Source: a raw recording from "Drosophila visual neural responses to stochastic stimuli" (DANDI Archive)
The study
The authors image neurons of the motion-detection circuit in the optic lobe of living fruit flies by two-photon microscopy during visual stimulation. They alter ion channel expression in single cell types to ask how the timing of excitatory and inhibitory inputs sets the speed tuning of motion detection.

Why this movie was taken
It is one of many recordings collected to compare visual responses in manipulated and control flies; it was not chosen for what it shows. This female fly overexpresses the potassium channel slowpoke in Mi1, a medulla neuron that excites the direction-selective T4 cells. Mi1 axons carry GCaMP6f (brighter when calcium rises; excitation 930 nm). One greyscale fluorescence panel; scale not recorded. The clip runs 0-59.69 s (195 frames, about 0.31 s apart), from raw frames 1087-1866 of 11577, 4 averaged per frame, so faster changes are blurred. Times assume 13 Hz (a header says 3 Hz, taken to be an error). The stimulus shown and its times are not stored. Frames appear already motion-corrected; 73 raw frames were moved back, so jumps or black margins may be artefacts. Contrast is fixed, with 1 px smoothing. Horizontal stripes or uniform flicker are probably stray stimulus light.

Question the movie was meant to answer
Does fluorescence in these Mi1 axons change over the session and, if so, where, when and with what time course?

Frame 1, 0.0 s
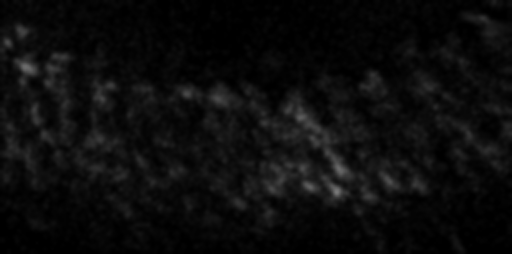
Mi1 neurons repeat once per column across the medulla, so each one reports brightness at one point in the fly's view. From other work, Mi1 is an ON cell: photoreceptor signals reach it largely through L1, whose glutamate is inhibitory, so when light increases and L1 hyperpolarises, Mi1 depolarises, with GABAergic inhibition also helping to create the ON response (PMC6845231). Calcium then enters its axon and drives acetylcholine release onto T4 dendrites in layer M10, where the timing of this excitation relative to inhibition helps set direction and speed tuning. Slowpoke is a calcium-activated potassium channel. Extra copies should let calcium and voltage together recruit more outward current, probably repolarising Mi1 sooner and shortening its responses, although this single fly cannot show that without a control.

At this moment the axons hold generally low calcium, with GCaMP6f dim along most processes. The columnar array shows as roughly parallel strands, upright on one flank and slanted on the other, with brighter varicosities near both edges of the band, which probably mark arbors in different medulla layers. One slanted process and its neighbouring swellings stand out, but a single frame cannot separate local activity from greater GCaMP content or better focus. Whether any column is responding must come from later change.

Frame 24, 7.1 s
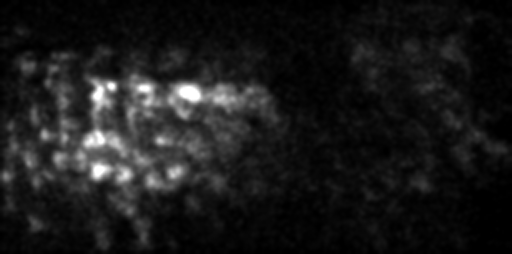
A wave of calcium is crossing the upright Mi1 columns, starting at 5.8 s in the outermost ones after several seconds of low, patchy signal. Neighbours join one after another, each roughly 0.2 s behind the last, and by 7.1 s the front has reached the first central columns while the outermost have already lost most of their gain. GCaMP6f brightens at swellings already faintly visible, so a focus change alone is unlikely. The rise spans three depths along the upright strands, probably the M1, M5 and M9/10 arbors known for Mi1, as expected if depolarisation spreads through each whole cell. Ordered recruitment suggests a bright bar or edge moving across neighbouring points in the fly's view, although the stimulus is unknown.

The slanted columns on the other flank have meanwhile fallen below their earlier level. They may be seeing a light decrease, or be suppressed by the antagonistic surround inferred for several medulla neurons in other work (PMC13211874). The slanted process noted at 0.0 s had already faded by 3.7 s, so its prominence was not just fixed GCaMP content. Extra slowpoke evidently does not abolish large calcium responses; whether it shortens them depends on the decay.

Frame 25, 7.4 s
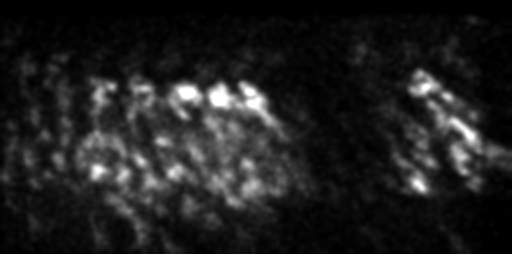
The active set of Mi1 columns has moved on within about 0.3 s. Calcium falls in the upright columns that led the response, at outer and middle arbors alike, while the next columns toward the slanted flank brighten from the outer swellings to the deeper arbors. The separate slanted group, dim a moment ago, lights up along its axons and swellings. These opposite changes in recognisable structures argue against stray light or a uniform focus shift.

The shift continues the ordered spread that began at 5.8 s, each outer arbor following its neighbour by about 0.17 s, so a bright pattern moving across the retinotopic array is likelier than flicker at unrelated points. The distant slanted group rises before the columns between have responded, so a single edge running straight along the imaged row does not explain everything. Its quick recovery shows that the earlier dip was reversible, without separating darkening from surround suppression. The fast partial decay is compatible with extra slowpoke current, but GCaMP6f kinetics and averaging limit its timing, and there is no control here.

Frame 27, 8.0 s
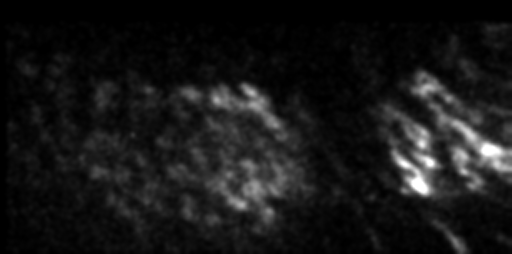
The response is ending across the upright Mi1 columns while it is sustained or still growing in the slanted ones. Calcium falls first in the upright columns farthest from the slanted group. Columns at the block's near edge hold on longer, and their deeper arbors brighten at 7.7 s before partly fading. Outer and deeper swellings of a column mostly dim together, as expected if the whole cell repolarises.

This graded decline strengthens the case for a bright pattern passing across the retinotopic array. In the slanted group, however, the far axon was already bright at 7.4 s and the nearer strands followed, so a single edge sweeping one way does not easily explain everything. A thin neurite near the slanted group also becomes visible, probably as calcium rises along it.

Much of the block's signal is lost within about 0.6 s, approaching GCaMP6f's own decay, so any slowpoke effect remains unresolved. The slanted group stays sharp, arguing against a uniform focus loss.

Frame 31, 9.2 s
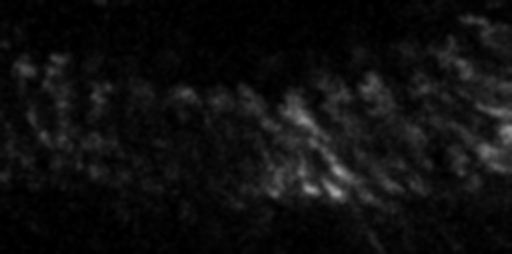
The Mi1 array goes nearly quiet, then a different set of columns switches on. The upright block sinks to low calcium by 8.6 s, and the slanted group follows, dim by 8.9 s. Within slanted cells the outer strands fade first while some deep swellings outlast them, possibly because larger varicosities clear calcium more slowly, although saturated display exaggerates their persistence.

By 9.2 s, columns in the formerly dark gap between the two groups brighten from outer arbors to deep terminals, within about 0.3 s. Their late turn, after both flanking groups, weakens the single-sweeping-edge idea and favours separate light increases at several points in the fly's view.

Neurites below the gap brighten at 8.3 s and fade by 8.9 s, before these columns do. The shifting black margin signals tissue movement, so a slight focus change may contribute to both appearances. The decline over roughly 0.9 s mixes the stimulus, GCaMP6f kinetics and any slowpoke effect.

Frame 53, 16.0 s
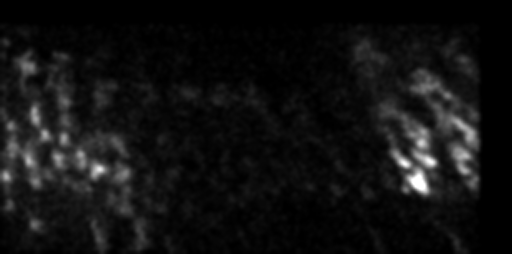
The gap columns complete a strong, brief Mi1 response, modest activity then drifts among their neighbours, and at 15 s a new wave begins. Gap cells peak at 9.5 to 9.8 s from outer arbors to deep swellings and lose half of that in most places by about 10.5 s, a response of roughly 1 to 1.5 s, not much longer than in the upright block. Border and upright columns rise weakly with them at 9.8 to 10.2 s. By 11.4 s activity has shifted toward the slanted group, lingers weakly through 12.6 to 13 s and fades by 13.8 s.

Far slanted axons begin rising by 14.8 s and peak at about 15.4 s. By 16.0 s they are already declining as the upright group starts, with the centre dark. In the upright columns, middle and deeper arbors gain before outer ones, unlike the first wave, where outer arbors led slightly. The wide black margins mark a large displacement, so tilted focus could contribute.

The flanks therefore respond in succession, about a second apart, which fits a moving pattern at least as well as separate light increases. Darkening or surround suppression could quiet the columns between. Slowpoke's share remains untestable.

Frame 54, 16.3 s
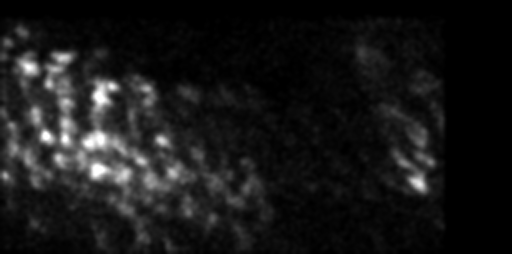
Calcium surges through the upright Mi1 columns and recruits neighbours toward the dark centre, while the slanted group declines. Within about 0.3 s, outer arbors that lagged at 16.0 s brighten strongly, an axon shaft appears between outer and middle swellings, and dim deep swellings light up farther inward. Depolarisation has now probably engaged the full length of these cells, so the earlier weakness of their outer arbors was temporary. It is unlikely to reflect a fixed, slower calcium build-up there, because the same outer arbors led the deep ones by about 0.2 s in the first wave. Changing focus, or deep swellings belonging to cells of neighbouring columns, could explain it; the tissue is still moving and the deepest neurites on this flank dim meanwhile.

Recruitment inward suggests light increasing at adjacent points in the fly's view, as with an advancing edge. The slanted strands still in view lose calcium but keep a bright deep swelling, as at 8.9 s; their farthest axons have left the field and cannot be judged. Despite extra slowpoke, Mi1 can again mount a large, fast response.

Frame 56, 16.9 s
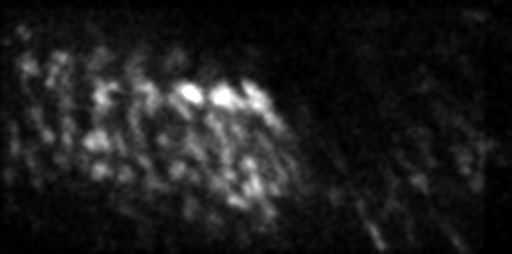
Calcium moves column by column from the upright Mi1 cells into the formerly dark centre. At 16.6 s the upright block is still active while the nearest central outer arbor brightens strongly, its neighbour moderately and the third barely. By 16.9 s all three are intense, axon shafts appear beneath them, and the upright arbors have dimmed in place. Each outer arbor follows its neighbour by about 0.15 s, close to the 0.17 s of the first wave and in the same direction, which makes a bright edge or bar crossing neighbouring points in the fly's view the likeliest cause, although ordered flicker is not excluded.

In the farther central columns, deep swellings brighten by 16.6 s, before the outer arbors surge. In the first wave these outer arbors instead led slightly, so the order probably depends on the pattern's path or the imaged plane rather than on slower calcium accumulation in outer arbors.

The slanted group keeps losing calcium, including its persistent deep swelling. Upright arbors drop within about 0.3 s, so Mi1 signals fall quickly here, but slowpoke's contribution remains untestable without a control.

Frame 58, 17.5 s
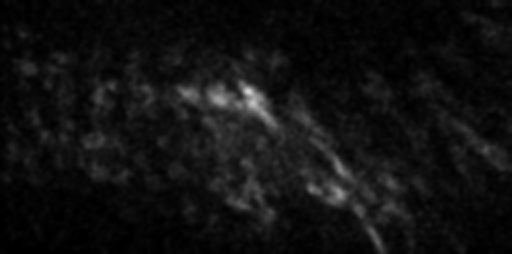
The wave of Mi1 activity is leaving the central columns and reaching the next cells toward the slanted group. Outer arbors fall in the order they were recruited: the first two are already dimming at 17.2 s while the third still gains calcium, and by 17.5 s all three have declined and the upright columns are nearly quiet. Each column stays above half its peak for just under a second, as in the first wave, which supports a bright edge or bar crossing neighbouring points in the fly's view.

Just beyond, deep swellings brighten at 17.2 s, and by 17.5 s a long slanted axon shaft is visible above them. Deep sites lead in this wave, but gap cells rose together at all depths at 9.2 s, so a built-in delay toward the outer arbors is unlikely; tissue shift could also have brought this shaft into focus. Far slanted axons brighten modestly again, so one edge may not explain everything.

Central deep swellings fade sooner than outer arbors because they peaked about 0.3 s earlier; their rates of decline are similar. Slowpoke's part in this decay remains unresolved.

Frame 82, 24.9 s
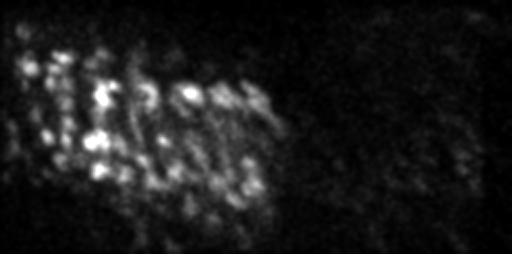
The Mi1 wave completes its passage, the array falls quiet, and then a new wave runs in the opposite direction. By 18.8 s the gap and nearer slanted cells carry high calcium from outer arbors to deep swellings. Nearer columns then decline first while far axons hold on until about 21.2 s, extending the earlier sequence.

Calcium is low at 22.5 to 23.7 s, apart from a weak rise in the first outer arbor of the gap. The border columns then light up at about 24.0 s, followed by central columns and finally the upright ones, each outer arbor about 0.18 s after the last. By 24.9 s upright cells are at full strength and border arbors are already falling. This reversal, at nearly the same pace, shows that the array has no fixed direction of spread, and fits a bright pattern moving back across the fly's view.

Outer arbors now lead deep ones by 0.1 to 0.4 s, so deep-first recruitment at 16 to 17.5 s was not a general property of Mi1. The slanted group stays dark, perhaps awaiting light or held by surround suppression. The renewed strong response shows that any earlier adaptation was reversible, even with extra slowpoke.

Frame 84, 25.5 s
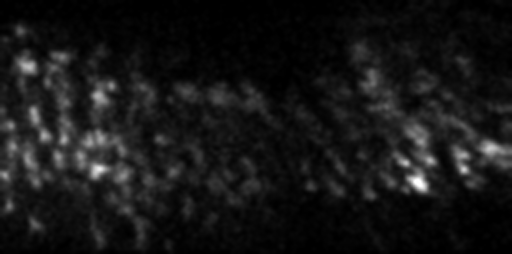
The reversed Mi1 wave is passing off the upright columns while the far slanted axons begin their own response. By 25.2 s, calcium has dropped sharply in central shafts, deep swellings and several outer arbors, while the upright columns hold on. By 25.5 s the centre is nearly quiet and the upright group has partly declined. Columns fall in the order they rose, border first at 24.9 s and farthest upright last at about 25.7 s, each staying above half its peak for about 0.8 to 1 s. This is the trailing side of the wave, as expected when a bright bar or edge moves on, with surround suppression a possible addition.

In the slanted group, the farthest deep swellings brighten at 25.2 s. By 25.5 s, more deep swellings and slanted strands are active, while nearer columns and outer arbors remain weaker. Recruitment starts on the far side, consistent with the reversed direction. Deep sites lead here, whereas the slanted outer arbors led slightly at 7.2 and 15.0 s. The vanished black margin signals tissue displacement, so refocusing may contribute, especially at the far edges. The rapid decay remains too close to GCaMP6f's limits to isolate slowpoke.

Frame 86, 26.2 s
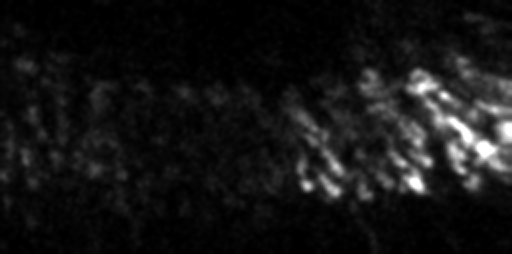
Calcium now floods the slanted Mi1 columns while the upright group falls almost silent. By 25.8 s a far slanted cell brightens from its deep swelling along the shaft to its outer arbor, which was dim at 25.5 s and gains further by 26.2 s. Most of the visible axon is then active, so depolarisation probably engages the whole cell; the deep-first order is not a stable feature, since outer arbors led in the central columns about 1.5 s earlier.

The slanted strands nearest the centre rise last, faintly at 25.8 s and strongly by 26.2 s, while their outer arbors still lag. Several columns between them and the far axons are meanwhile slipping from their 25.8 s level. This far-to-near recruitment, over about half a second, runs in the same reversed direction as the wave that has just crossed the centre, which supports a bright pattern moving opposite to the earlier passages. The far axons stay bright and intervening cells respond unevenly, so the pattern was not a single clean edge.

Upright cells lose calcium at all depths over about 0.6 s, probably as light decreases there. Their arbors dim in place, favouring a true decline, though slowpoke's share remains unknown.

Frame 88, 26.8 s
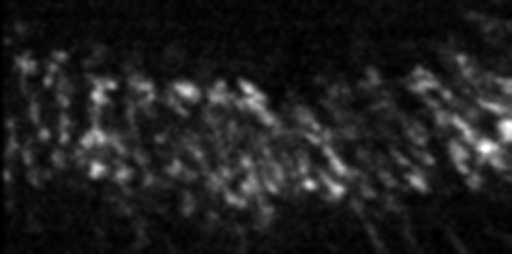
Mi1 activity ends its one-sided phase: the silent upright and central columns switch on almost together while the slanted group loses calcium. At 26.5 s only the columns just centreward of the nearest slanted strands join in, through faint deep swellings, continuing the far-to-near spread by a short step. By 26.8 s outer and deep arbors brighten across the rest of the array, with some shafts between them. Earlier waves took about 0.15 to 0.18 s to pass from one column to the next, so a wave at that pace could not have crossed all these columns within about 0.3 s. The background outside the array also rises several-fold at this moment and carries faint horizontal stripes, probably stray light from a brighter display. A new, broader stimulus is therefore the likeliest cause, although stray light itself cannot explain brightening here alongside dimming in slanted cells.

In many central columns outer arbors are at least as bright as deep ones, again without a deep-first order.

Slanted cells decline gradually over 0.6 s, the largest deep swellings lasting longest. Thin neurites below the array also become clearer, though tissue movement may contribute.

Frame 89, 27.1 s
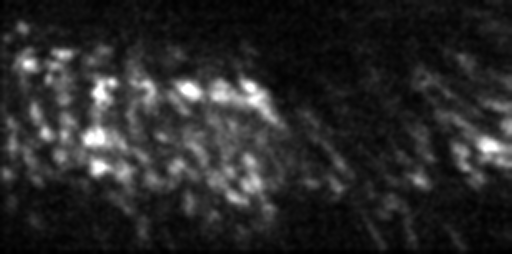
Mi1 calcium keeps building across the upright and central columns, now by strengthening cells already active at 26.8 s rather than recruiting new ones. Outer arbors gain along the whole row, and middle and deep swellings of the upright cells brighten with them, so depolarisation probably still engages whole cells. No column-by-column order appears, which favours a broad light increase over a slowly sweeping edge, though a faster pattern would be blurred here. Haze rises between the active processes more than in the tissue outside the array, so it probably comes largely from out-of-focus Mi1 neurites rather than stray light.

The response now ends abruptly. Columns just beyond the last bright outer arbor lose calcium along their shafts and deep swellings within about 0.3 s, while their immediate neighbours gain. Light probably fell there, perhaps with surround suppression sharpening the border. Far slanted cells fade too, except for a persistent deep swelling. Opposite changes side by side argue against focus alone; slowpoke's share in the decay remains unknown.

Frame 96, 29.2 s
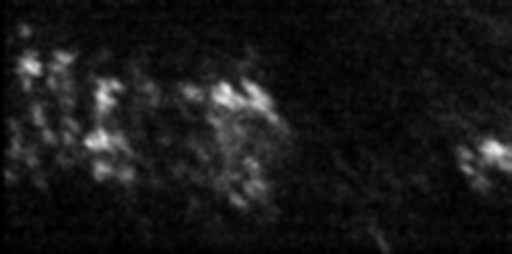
Mi1 activity narrows from a broad response into two sustained clusters. The array is still widely active at 27.4 s, but the columns between the upright group and the central border then lose calcium, with outer arbors, shafts and deeper swellings falling together. The columns next to the upright cells go first, losing more than half of their signal by 28.3 s, and their neighbours follow. The upright cells and the last columns before the border decline more slowly, by about a third at their outer arbors and nearly half at their deep ones by 29.2 s. From other work, Mi1 answers a step of light with a transient that settles to a plateau within 2 s (PMC6845231), so part of this decline may be ordinary adaptation. Light staying high at two separate points, with the columns between losing their drive, would explain the clusters.

Beyond the border, slanted axon shafts fade by 27.7 s and the neighbouring cells stay quiet, so the boundary has remained in place for about 2 s, which argues against an edge still sweeping. Far deep swellings persist; they dimmed earlier, so high GCaMP content alone is unlikely.

Neighbours thus combine rapid loss with a sustained response, so extra slowpoke does not impose a fixed brief response; sustained drive probably sets the duration here.

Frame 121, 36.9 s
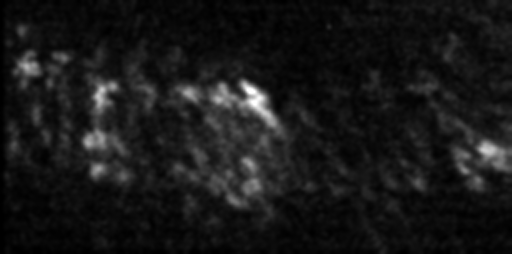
Mi1 activity has settled into a slower regime: the same columns keep raised calcium for almost 8 s, with modest rises and falls rather than large waves. Upright cells, the columns before the border and the far deep swellings dim together at 30.5 to 30.8 s. Most recover by 31.7 s, though unevenly, with one upright column gaining most at its outer and middle arbors. The last outer arbor before the border stands out from 33.2 s.

At 33.8 s slanted shafts and deep swellings in the gap brighten in place while the rest of the array is low. The other columns follow at 34.2 s, stay higher with fluctuations to about 36.3 s, and partly fade by 36.9 s, by which time the gap has long dimmed. The thin neurite below the array is faint at 33.8 s but visible at 34.2 s with the gap shafts still bright, so a focus change alone does not account for them.

Steady light with changing local brightness could maintain this activity. The small fluctuations of upright and central cells tend to accompany the background light, which favours visual drive, although movement could modulate both. The persistent pattern may still partly reflect unequal resting calcium or GCaMP content. Without stimulus timing, this plateau says little about slowpoke.

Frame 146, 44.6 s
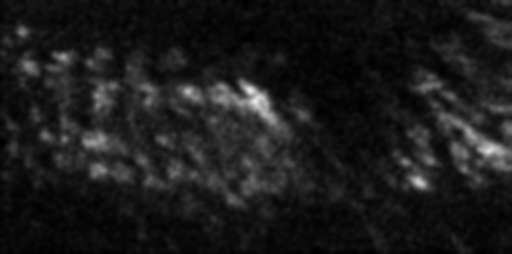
The plateau breaks when the gap columns fire a strong, brief response, and the slanted Mi1 columns then become active again. Before this, upright cells lose signal at all depths in short drops at 38.5 and 39.4 s, with a partial recovery between, while the cluster before the border declines less. By 42.2 s much of the earlier pattern has returned. Such brief shared drops could be weakened drive or focus excursions.

At 42.5 s the gap shafts and deep swellings brighten several-fold while upright and central columns fall by up to half. They peak at 42.8 s, as bright as in the earlier waves and far above their level in the quiet first seconds, so calcium must have risen there and refocusing cannot explain it. Slanted outer arbors, shafts and a deep swelling follow by 43.4 s, when the rest of the array has also recovered. Gap columns have largely faded by 44.6 s while slanted cells decline only slightly. This sequence, gap first and slanted group later, fits a change of light moving across part of the fly's view, lasting longer for the slanted group.

The persistent deep swelling hardly gains. Slowpoke's influence cannot be judged.

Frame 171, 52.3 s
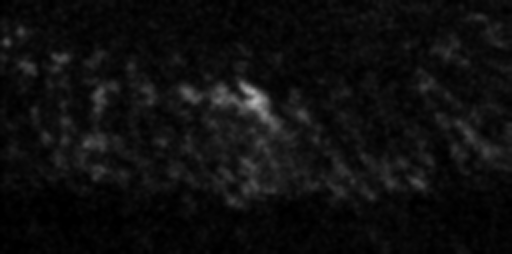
Mi1 activity contracts abruptly to the few columns before the border, then begins to spread faintly again. Slanted cells hold high calcium, with fluctuations, through 46.8 s, as does an outer arbor just beyond the border. Between 46.8 and 47.4 s slanted and upright cells lose most of their signal at all depths, and the outer arbor beyond the border goes dark with them. The long-lasting far deep swelling fades too, so its brightness was not fixed GCaMP content. Upright outer arbors partly recover by 48.9 s, but their deep signal stays low.

Border columns fall only by about a third, regain bright outer arbors by 48.6 s and gain calcium in a deep cluster from 48.6 to 51.1 s. This different course makes a uniform focus loss unlikely and suggests local light stayed high there while drive ended elsewhere. By 52.3 s that deep cluster has faded, while slanted shafts and deep swellings between border and slanted group reappear weakly from 52.0 s.

The slanted decline takes about half a second, within the range of GCaMP6f's own decay of roughly 1 to 5 per second at 20 °C (PMC5138832). It therefore looks like drive ending quickly rather than slow adaptation, and slowpoke's share remains unknown.

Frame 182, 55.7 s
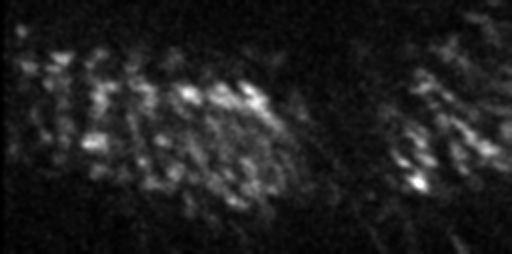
Mi1 columns across the whole array now rise and fall in quick succession, with the gap columns briefer and often ahead. At 52.6 s GCaMP6f jumps at outer, middle and deep arbors of upright, border, gap and slanted cells alike. The gap shafts then fade by 52.9 s while both flanks hold or still gain. The array sinks by 54.2 s, partly recovers at 54.5 s, and is low again at 54.8 to 55.1 s. Gap shafts brighten a little at 55.1 s, before the flanks and centre become strong at 55.7 s, when the gap is already dimming.

The gap therefore tends to lead by about 0.3 to 0.6 s, as it did at 33.8 and 42.5 s. Repeated light changes reaching these points in the fly's view first, with a brief response or surround suppression ending it, could produce this.

Thin neurites below the array are clear at 52.6 s together with bright gap shafts, so movement between two focal depths does not explain the alternation, although some movement may still contribute. The slanted deep swelling returns in place and matches the rise of its own axon. These drops follow the stimulus at an unknown delay and cannot be read as a slowpoke effect.

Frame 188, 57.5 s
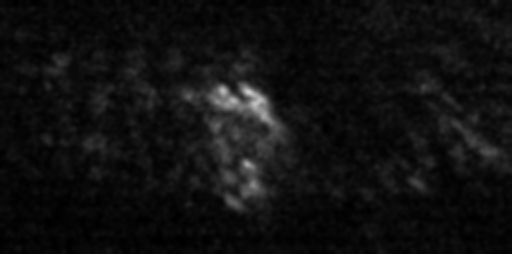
Mi1 activity collapses from a broad response to the few columns before the border. Gap shafts brighten at 56.3 s, just before upright, central and slanted cells reach a joint maximum at 56.6 s, the same order as at 55.1 to 55.7 s. GCaMP6f then drops steeply at all depths in upright and slanted cells, losing about half within each 0.3 s, and by 57.5 s the flanks are nearly quiet. The border cells lose much less, at most about a third, and by 57.5 s they regain signal in outer arbors, axons and deep swellings.

This resembles the contraction at 46.8 to 47.4 s and fits light staying high, or returning, at a few points while the rest darken, perhaps with surround suppression. Slanted cells fade in place as border cells recover, so a uniform focus loss cannot explain the final pattern. The near-simultaneous drop, close to GCaMP6f's own limit, could still include brain movement and does not isolate slowpoke.

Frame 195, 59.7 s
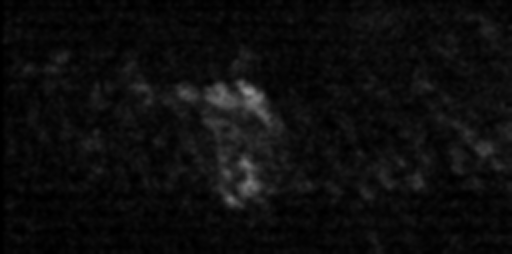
Mi1 activity stays confined mainly to the border columns, whose calcium fluctuates without spreading into a new wave. GCaMP6f falls by 57.8 s, stays low through 58.5 s, returns by 59.1 s from outer to deep arbors, then declines again by 59.7 s. Deep swellings lose proportionally more than outer arbors at 57.8 s and reappear in the same places. The adjacent central outer arbor joins the 59.1 s peak and remains faintly visible as border cells dim, a weak sign that drive extends to that column.

Flickering light around a locally bright point could produce this. However, the faint slanted axon rises and falls with the border cells, so focal movement may contribute, and these drops are not secure evidence of repolarisation.

Across the clip, Mi1 calcium changes by column, from brief sequential waves to clusters sustained for seconds. Without stimulus times or a control fly, slowpoke's effect on that timing remains unresolved.

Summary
Mi1 neurons repeat once per medulla column, so their axons map light across the fly's view. From other work, light increases depolarise Mi1 through L1 with help from GABAergic inhibition (PMC6845231), calcium enters the axon, and acetylcholine release excites T4 cells.

Calcium began low, then three waves crossed the array. The first ran from the upright columns to the central border at 5.8-7.4 s, with the slanted group active at 7.4-8.3 s and the gap between them at 9.2-10.2 s. The second began in the slanted group (about 15 s), then ran in the same direction from upright cells at 16.0 s through the centre and gap to the slanted cells by 18.8 s. The third ran backwards, from the border at 24.0 s to the upright cells at 25 s, and from far slanted cells into the gap by 26.5 s.

At 26.8 s upright and central columns switched on almost together as background light rose. From then on, patchy activity lasted for seconds. The gap flashed at 42.5-42.8 s before the slanted cells (43.4-46.8 s), which fell abruptly by 47.4 s. Broad responses returned at 52.6-56.9 s, and the border columns remained the main active cells at 59.7 s.

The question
Partly answered: Mi1 fluorescence clearly changes, by column and in order. In the waves each outer arbor follows its neighbour by about 0.15-0.18 s and stays above half its peak for 0.8-1 s. Recognisable arbors change in place and neighbours change oppositely, so stray light or uniform defocus cannot explain it all. Moving bright patterns before 26.8 s and a brighter, changing display afterwards are the likeliest causes, but the stimulus is unknown.

Later clusters last several seconds (28.3-36.9 s), yet sharp falls still take about half a second (46.8-47.4, 56.6-57.5 s). Shared dips at 30.8, 38.5 and 39.4 s may include focal movement. Averaging and GCaMP6f kinetics limit fast timing. Control recordings elsewhere in the dataset show other activity patterns, so slowpoke's effect is unanswered, and this clip covers only part of the session.

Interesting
1. Waves cross the same columns in both directions at nearly the same pace, so the order probably comes from the visual pattern rather than the tissue. I am fairly confident. Deep swellings led outer arbors in the second wave but lagged in the first and third across upright and central columns, which argues against a fixed delay between arbors; the imaged plane may set the order. Bars moved in known directions during volumetric imaging would test both.

2. After 26.8 s the gap columns often brighten 0.3-0.9 s before the other columns peak (33.8, 42.5, 52.6, 55.1, 56.3 s), while border cells stay active when others fall (47.4-51.1, 57.5 s). Different receptive fields, surround suppression or unusual cells could cause this. The timing is moderately certain, its cause is not. Mapping receptive fields would show whether it follows the light.

3. The same columns give brief responses and sustained ones, so extra slowpoke does not fix one duration. Input duration or adaptation state may dominate. I am confident of the contrast but not the mechanism. Repeated flashes of set lengths in control and overexpressing flies would test it.

